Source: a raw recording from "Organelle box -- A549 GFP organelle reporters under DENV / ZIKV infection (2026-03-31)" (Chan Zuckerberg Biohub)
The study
Live A549 human lung adenocarcinoma cells, each well carrying one GFP-tagged organelle marker, were imaged in 3D every 6 h on a spinning-disk confocal in two uninfected wells, one dengue-virus well and one Zika-virus well. The collection allows organelles to be compared across these conditions.

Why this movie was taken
It is one of 9 fields from the dengue well (C1) with the SEC61B marker; nobody chose it for what it shows. Left panel: GFP-SEC61B, marking endoplasmic reticulum, as a maximum projection that may not span the full cell depth (gamma 0.7, fixed contrast; the brightest parts can saturate). Right panel: the same field in label-free phase, one plane, reconstructed from brightfield. Scale 0.352 µm per pixel, about 210 µm per panel. There are only 4 frames, at 0, 6, 12 and 18 h after the first; filming began a few hours after virus was added, and the exact delay and dose are not given. No channel reports which cells are infected. Cells can move, divide or detach unseen between frames. Bleaching, drift and focus are not corrected. Fields of one well may overlap and are not independent replicates.

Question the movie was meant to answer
Does the amount or distribution of the ER marker, or the shape, number or phase appearance of the cells, change over 18 h in a dengue-exposed well, and if so, in which cells and when?

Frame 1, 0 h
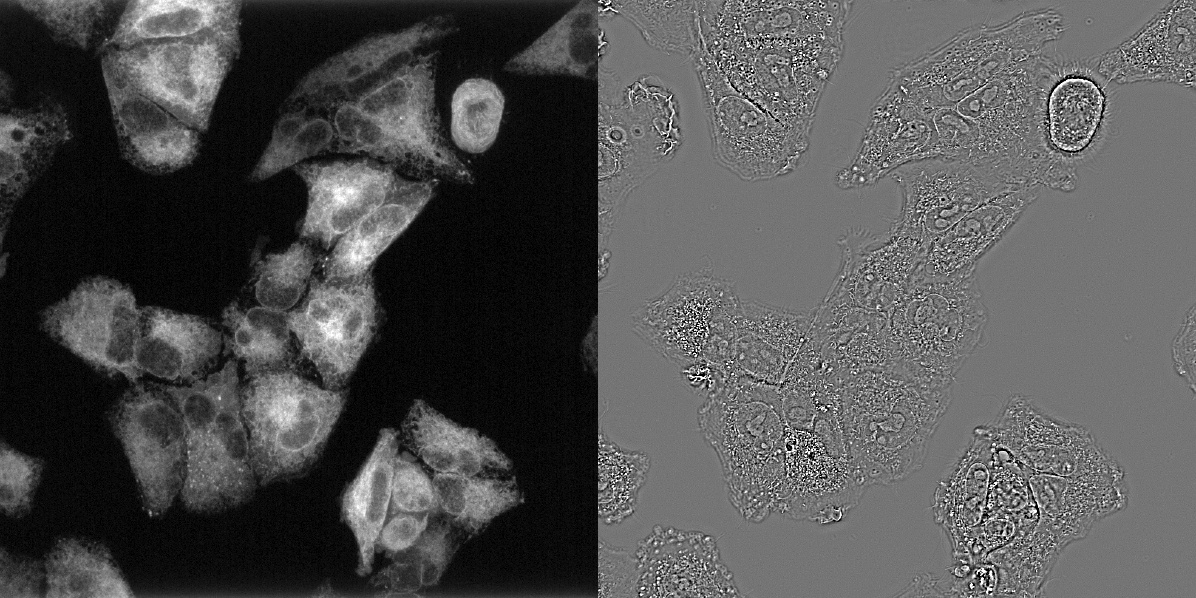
These A549 cells are lung epithelial cells growing as flat islands with bare substrate between them, and the experiment asks whether dengue exposure reshapes their endoplasmic reticulum. SEC61B belongs to the Sec61 translocon, through which ribosomes thread new secretory and membrane proteins. Its tag outlines nuclear rims because the outer nuclear membrane is continuous with the ER, and it extends from dense ER beside the nucleus to a lacy network at the thin cell margins. Other work shows that flaviviruses, dengue included, replicate in vesicles folded from ER membrane. Single vesicles are far too small to resolve here, but they can gather into a perinuclear compartment large enough for a light microscope (PMC10754076).

Most cells are spread and in interphase, with intact nuclear rims and nucleoli visible in phase. SEC61B level already varies several-fold between neighbours, probably from unequal reporter expression and cell thickness, so brightness alone does not identify infection. Several cells concentrate ER on one side of the nucleus. Cells in uninfected wells do the same, so this is ordinary ER polarity and not a sign of virus. One compact, phase-bright cell beside the upper island has rounded up, with retraction fibres all round it and marker surrounding a darker centre without a nuclear rim; it is probably in mitosis. A few spread cells are strongly granular in phase, which may reflect vesicles, lipid droplets or stress. This is the baseline, not a virus-free state.

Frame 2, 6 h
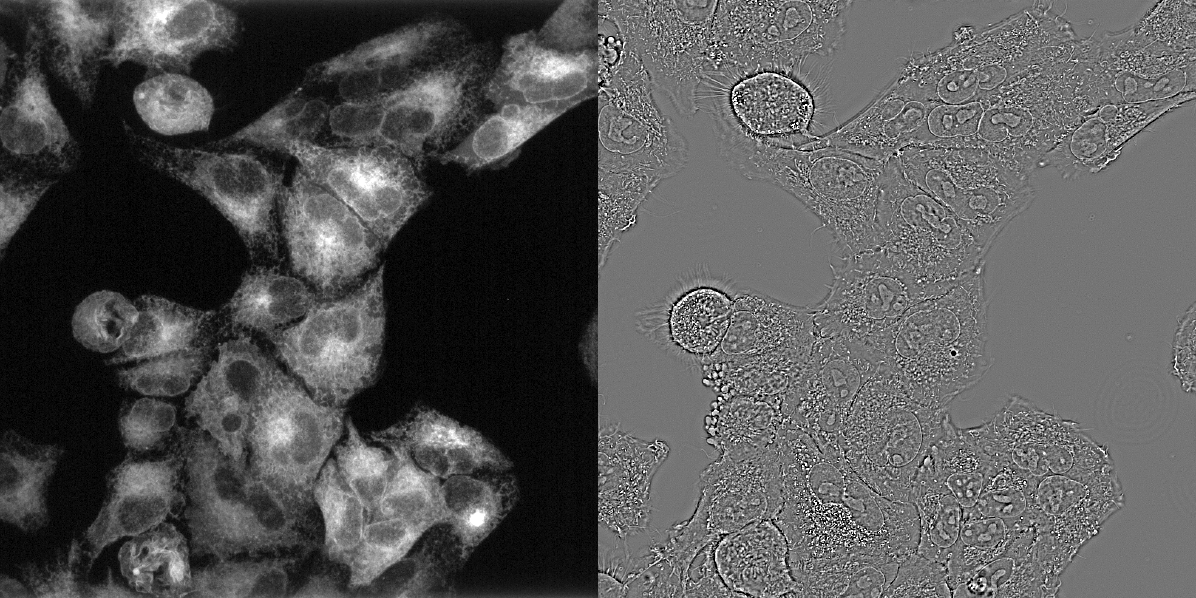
The cells stay attached and motile, and their ER becomes more polarised within each cell. The islands have spread and joined, with the lower group now touching the central one. In several central cells SEC61B gathers into a bright patch beside or in the notch of the nucleus, thinning outward to a clearer lacy network. Microtubules normally organise ER around the centrosome, and flatter cells show the network better. Uninfected cells filmed on the same schedule gain similar diffuse patches: ER well above its surroundings covers about 2.5% of the cell area here and 1.6 to 1.9% in two uninfected fields. Spreading therefore explains most of this change without virus. One compact, very bright focus in the lower island stands apart from these diffuse patches and is worth following.

The earlier rounded cell is no longer there. Two flat cells now lie nearby, but six hours cannot show whether they are its daughters. Three other cells are now round, two with radiating retraction fibres, favouring mitosis; one of these shows a dark, marker-free band at its centre, as condensed chromosomes would leave. The lowest has clumped marker around dark voids, so stress or death remains possible. Nuclear rims persist in spread cells, and widespread death is not visible.

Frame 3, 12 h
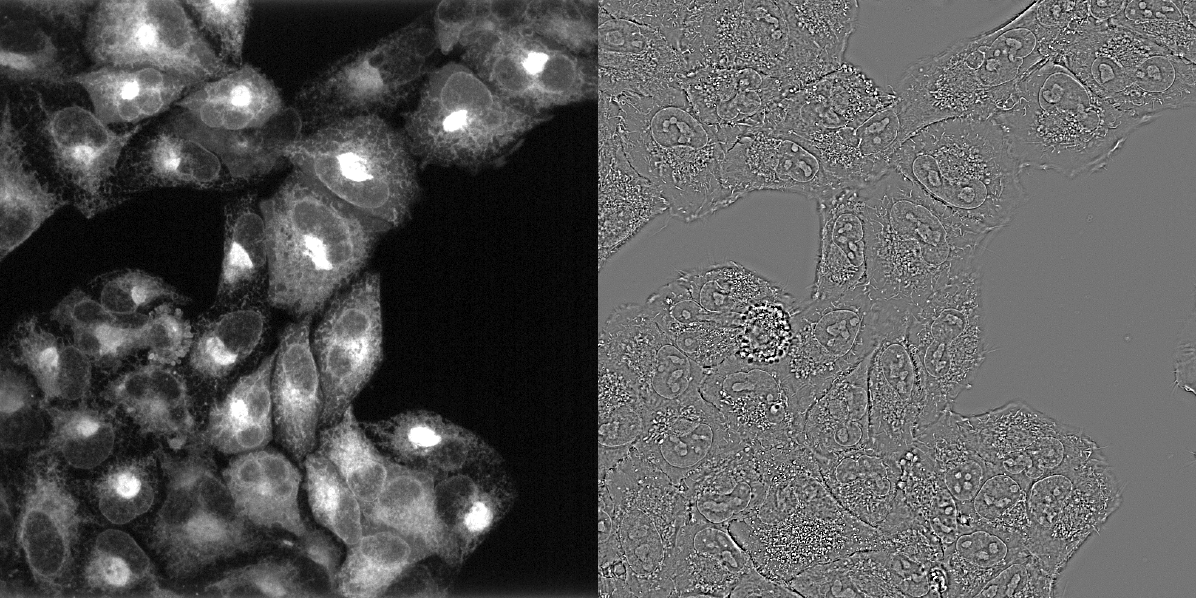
In many cells the ER has reorganised: SEC61B now packs into one dense, sharply bounded mass beside the nucleus, often nestled in a nuclear notch. ER well above its surroundings has risen from about 2.5% to 6.6% of the cell area. The compact focus in the lower island has grown, and central cells that held diffuse patches now hold dense masses. Uninfected cells carrying the same reporter keep diffuse patches (about 1.3%) and form no such masses, while other fields of this dengue well change alike (7 to 8%). Spreading, focus or reporter-driven stacking alone is therefore a poor explanation. Dengue replication probably drives the change, gathering ER into a perinuclear compartment as described for dengue and Zika (PMC10754076). Its appearance in many cells within one interval would fit a shared first round of infection, though a single dengue well and no viral label leave stress or a well effect open. Saturation hides how much marker accumulated in the masses.

Nuclear rims and peripheral lace persist, so the network is not collapsing wholesale. Several cells, including some in the lower island, still have diffuse ER, perhaps uninfected or lagging. The islands have filled in, and the earlier round cells are no longer recognisable. One cell in the left group is covered in SEC61B-containing blebs and is rough in phase, probably dying, though blebbing at mitotic exit is possible. Its neighbours remain flat and attached.

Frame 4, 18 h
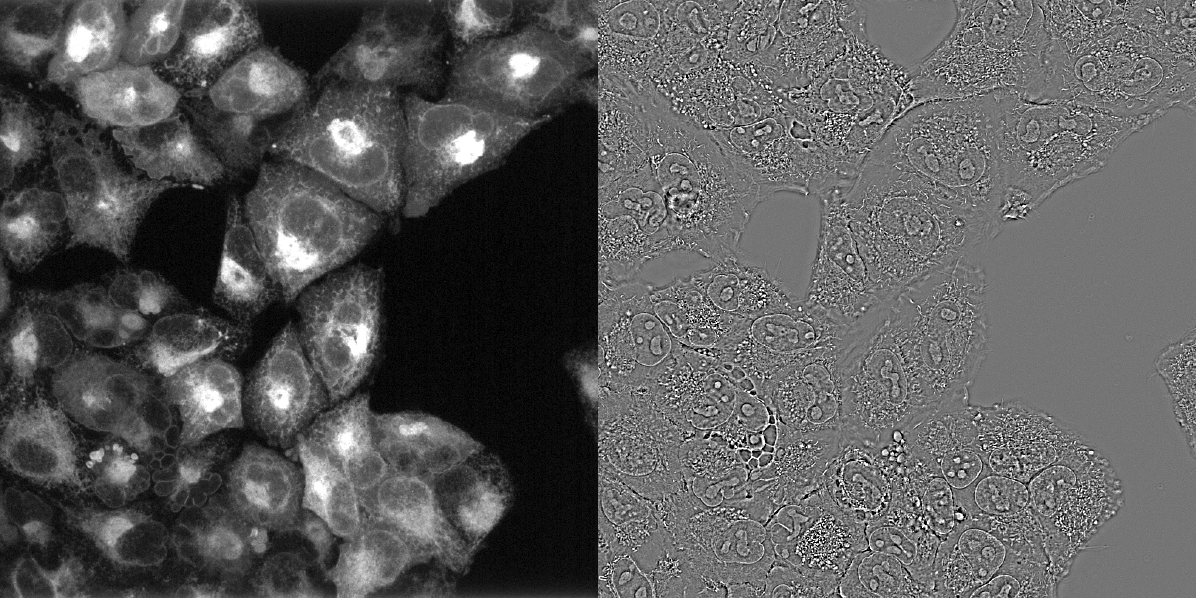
The condensed ER is now changing shape rather than simply growing; it still covers about 7% of the cell area. In several central cells the SEC61B mass has become ragged or opened into a ring around a darker core, while nuclear rims and peripheral lace persist. Saturation could have hidden a core earlier. In other work dengue and Zika both form ring-shaped ER compartments beside the nucleus, and in Zika-infected cells the centrosome sits in the core with Golgi nearby (PMC8699624). The core here may be the same, which no marker confirms.

In the outer lower island two cells go the other way. Their compact masses have softened, one shrinking and the other becoming diffuse. Both keep their places and their nuclei, so division is unlikely; dispersal or a change of cell height could explain it. Two neighbours in the same island brighten beside the nucleus meanwhile, so this is a difference between cells and not a general fading.

The lower-left group shows local change. SEC61B outlines a cluster of clear compartments that phase also resolves as smooth pockets at the cell edges; they may be swollen ER, other vacuoles, blebs or fluid trapped between cells. The petal-shaped outlines just below are probably a lobed nucleus around its ER mass, a form also seen in uninfected cells. A nearby cell carries bright SEC61B globules beside a lobed nucleus and a mass that both look intact, so its ER has not broken up wholesale. The earlier blebbing cell is no longer identifiable. Most cells stay attached, and infection status remains unproven.

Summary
SEC61B marks the ER, where these cells make secretory and membrane proteins and where, in other work, dengue builds its replication compartments. At 0 h the ER forms a broad perinuclear network thinning toward the cell margins, with uneven marker levels. By 6 h the islands have spread and joined, and several cells concentrate ER beside the nucleus, little more than uninfected cells do. By 12 h many cells in several islands carry a dense juxtanuclear mass, while nuclear rims and peripheral lace persist, so the ER is locally reorganised rather than lost. By 18 h some masses are ragged or ring-like; two cells in the outer lower island look more diffuse while neighbours brighten. Uninfected cells with the same reporter form no comparable masses, and other dengue fields do, so viral gathering of ER membrane is the likeliest cause and reporter-driven stacking alone is unlikely. Rounded cells at 0 and 6 h, some probably mitotic, are followed by fuller islands, through division, migration or both. Damage stays local: one blebbing cell at 12 h, then a cluster of clear compartments and a cell with bright ER globules at 18 h.

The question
Largely yes for distribution. ER well above its surroundings covers about 0.5, 2.5, 6.6 and 7.2% of the cell area at 0, 6, 12 and 18 h. Two other dengue fields reach 9 to 10% by 18 h, while two uninfected fields stay below 2% throughout, so the change separates from controls between 6 and 12 h. Mean marker per cell area stays within about 10%, as in the uninfected fields, which favours redistribution over a large gain, though saturation, projection and thickness prevent a true total. Cells cover about 40% of the field at first and 65% at the end; uninfected fields fill in similarly, so no growth defect is visible, and movement through the field prevents a count of divisions. In phase, most cells stay attached with intact nuclei and no uniform change matches the ER masses; rounding, blebbing and clear compartments affect only a few. The movie cannot say which cells are infected. Fields of one dengue well are not independent replicates, so proof needs more wells and a viral label.

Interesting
1. ER masses often sit in nuclear notches, and some surround a dark core at 18 h. Uninfected cells also have lobed nuclei with ER in the notches, so the mass need not have made the notch. Dengue and Zika form similar rings, with the centrosome in the Zika core (PMC8699624). Published results differ on microtubules: they were needed to organise the Zika compartment in that study, but Zika ER clusters still converged without them in another (PMC10754076). Co-image pericentrin, a Golgi marker and viral NS3 or dsRNA, and depolymerise microtubules.

2. Two compact masses in the lower island soften between 12 and 18 h while neighbouring cells brighten. The cells keep their places and nuclei, so I am fairly sure they are the same ones and did not divide. Condensation may be reversible, or the cells may have changed height. Image every 10–15 minutes in full 3D with a nuclear label, alongside uninfected SEC61B cells.

3. At 18 h SEC61B outlines clear compartments that phase also resolves. These may be swollen ER, as in paraptosis-like vacuolation, other vacuoles or blebs with ER pressed around them, or fluid pockets between cells; the petal-shaped outlines beside them are probably nuclear lobes. The compartments are clear, their identity uncertain. Test with a luminal ER marker, a nuclear label, LAMP1, a membrane dye, death reporters and correlative electron microscopy.

